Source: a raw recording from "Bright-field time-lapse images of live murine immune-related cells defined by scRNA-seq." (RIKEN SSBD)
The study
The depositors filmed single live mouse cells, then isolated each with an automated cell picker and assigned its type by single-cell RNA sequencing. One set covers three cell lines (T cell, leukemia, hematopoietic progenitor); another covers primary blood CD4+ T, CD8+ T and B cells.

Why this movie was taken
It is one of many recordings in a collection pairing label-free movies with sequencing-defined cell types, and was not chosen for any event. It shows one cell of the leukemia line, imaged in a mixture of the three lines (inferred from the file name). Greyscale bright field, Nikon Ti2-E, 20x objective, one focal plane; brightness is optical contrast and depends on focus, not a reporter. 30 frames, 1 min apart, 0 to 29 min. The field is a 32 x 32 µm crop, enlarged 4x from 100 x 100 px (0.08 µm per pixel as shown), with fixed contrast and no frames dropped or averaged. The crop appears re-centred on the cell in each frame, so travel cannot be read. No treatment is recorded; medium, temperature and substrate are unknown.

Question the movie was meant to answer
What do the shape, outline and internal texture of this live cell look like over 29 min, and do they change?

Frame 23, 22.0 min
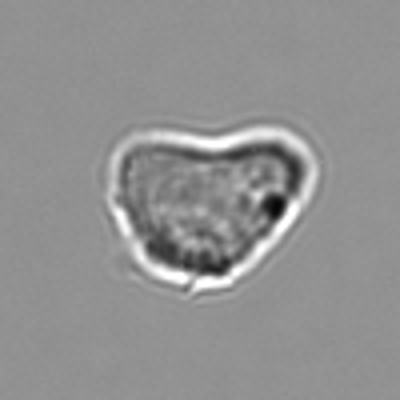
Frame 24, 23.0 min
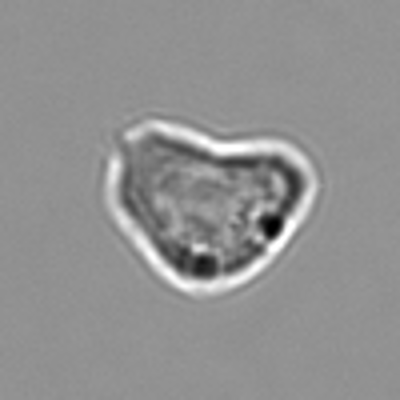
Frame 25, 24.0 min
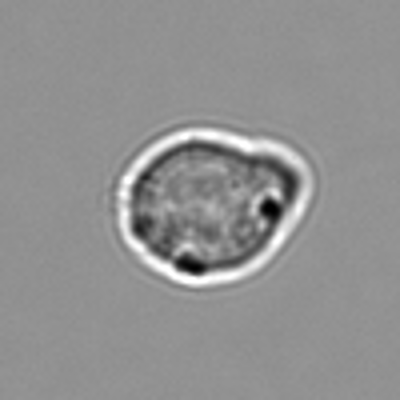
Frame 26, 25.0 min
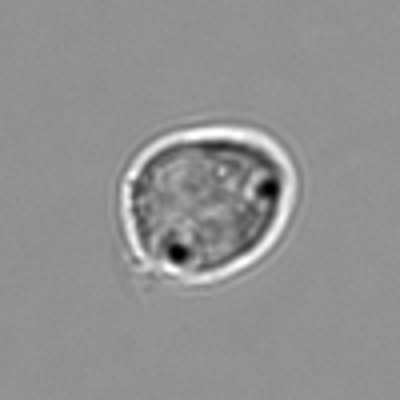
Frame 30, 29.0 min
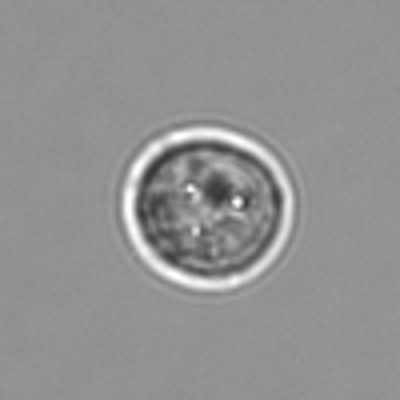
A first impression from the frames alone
The cell becomes round and smooth yet travels back toward its former rear. Seen: earlier rounded states come with little net travel, but from 25 to 29 min the notes record about 18 µm of movement, read against faint background texture, with no visible front from 27 min. The ragged process is on the trailing side at 26 min. Inference: the cell could detach and drift or roll, reverse polarity with a front hidden above or below focus, or move by cortical flow or blebbing without a visible lamella. The crop is re-centred, so the travel estimate itself needs checking.

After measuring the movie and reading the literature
A rounded leukemia cell retreats toward its rear
One mouse leukemia cell, after crawling one way for about 23 minutes, lost its ragged front, became round, and moved about 19 micrometres back toward where it had come from in four minutes, roughly along a faint line at its rear; what moved it is unknown.

What cannot be tested comes first. The cause of this movement needs the uncropped field, with passive debris and neighbours, and this record holds only a crop re-centred on one cell. No mechanism below is established, and the event is single: one cell, and none of five other movies, of which three show moving cells.

The observation itself holds. The background around the cell carries a weak, permanent texture that registers all 29 frame pairs with one clear peak and stays consistent over gaps of up to 16 min. The cell crawls left and down, ragged process in front and dark granule behind, pauses near frames 24-26, then travels 19 um back in four minutes. Its outline becomes round, its area falls to 152 um2, the ragged process is gone by frame 28, and no protrusion stands out afterwards in this focal plane.

Could processing have made it? Re-centring hides travel but cannot create it once the background is registered, and no frames were dropped or averaged. Enlargement does not matter at this scale. But the texture is probably a camera or optics pattern: p2_30 and p14_95, from different plates, share a patch (r 0.68-0.70, about one frame deep in p2_30). The travel is therefore relative to the camera. A stage shift is unlikely because p2_53 lacks it, still cells p12_46 and p14_95 hold within about 1 um, and a bead in p14_84 holds within about 1 um for frames 2-14; all but p2_53 are from other plates, and no shared dish is proven.

A faint line leaves the granule side at 21 degrees, and the net return is at 22 degrees. With independent background references the line is found again in frames 25, 27 and 28 in both splits, but not in frame 23. It could be a trailing fibre along which the cell returned once its front let go. Against this, whether the line is fixed to the dish or moves with the cell is not resolved, the single steps scatter from 0 to 56 degrees, and a free cell under ordinary tether tension should recoil much faster.

Flow remains a serious rival. A progenitor with the same plate number moves fast in +x in the same minutes; a leukemia cell with that number does not, and headings differ by 40 degrees. An active reversal with a hidden front is also possible.

The nearest opened paper (PMC8257581) shows cells retracing footprints; rounding with retraction fibres and tether retraction are also known. What would be new is only their combination in this cell.

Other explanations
1. Flow or convective drift of a loosely attached cell, about 0.3. FOR: round and frontless; p2_30 (progenitor, same plate number) moves +x at 8.9-15.6 um/min in its last five steps, 49 um net in frames 26-30. AGAINST: p2_53, same plate number, moves 3.6 um, mainly -x, in those minutes; x-step correlation with p2_30 is 0.41, and 0.01 without the last four steps; headings differ by about 40 degrees. Whether these cells shared a dish is unknown, so this is not decided.
2. Active reversal with an unseen front, or cortical flow or blebbing, about 0.25. FOR: speed is within its earlier crawling range (steps up to 8.8 um). AGAINST: no protrusion in any sector in frames 28-30; the dark granule fades toward the centre (r 4.8, 3.1, 2.5, 1.3 um) rather than marking a new rear.
3. Rolling without slip would carry the granule about 170 degrees round; it goes from edge to near centre, so it is not supported. Slipping rotation, as in flow, is not excluded; granule identity in 28-30 is inferred.
4. Stage shift, about 0.05: see full report. Registration error is excluded.

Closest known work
Nearest opened: PMC8257581 (passages read), MDCK cells reverse and retrace their own footprints on patterned tracks; same in returning toward visited ground, different in cell type, hours not minutes, no rounding, no fibre. PMC10165398 (passages read): HeLa cells round after partial adhesion loss and leave retraction fibres; the passages report no return travel. PMC8230032 (passages read): leukocyte tethers up to about 20 um can retract given time; made under shear. PMC4928115 (passages read): rear tethers of rolling neutrophils bear load, and breaking one makes the cell jump forward. Not opened: PMC3514515 (Liu and Shao 2012, spontaneous tether retraction of human neutrophils), probably nearer by title but not in the collection. PMC12148041 (swimming migration), abstract only. Left as new, if real: the combination, in one crawling leukemia cell with no recorded flow.

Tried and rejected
Corrected after checking: my first claim that the line is stationary in the dish in frames 24-27. The cell's motion in 26-27 is almost wholly along the line (2.96 along, 0.56 across), so that test could not tell fixed from co-moving; its background reference was also shared between frames, fixed in a check by disjoint references. Rejected: registration artefact; no-slip rolling. Inconclusive: sub-pixel phase test for a camera-fixed texture (0.76 in y, 0.20 in x). Weak: the first per-frame line search, near its own null in most frames. No background overlap was found between the main movie and the other five.

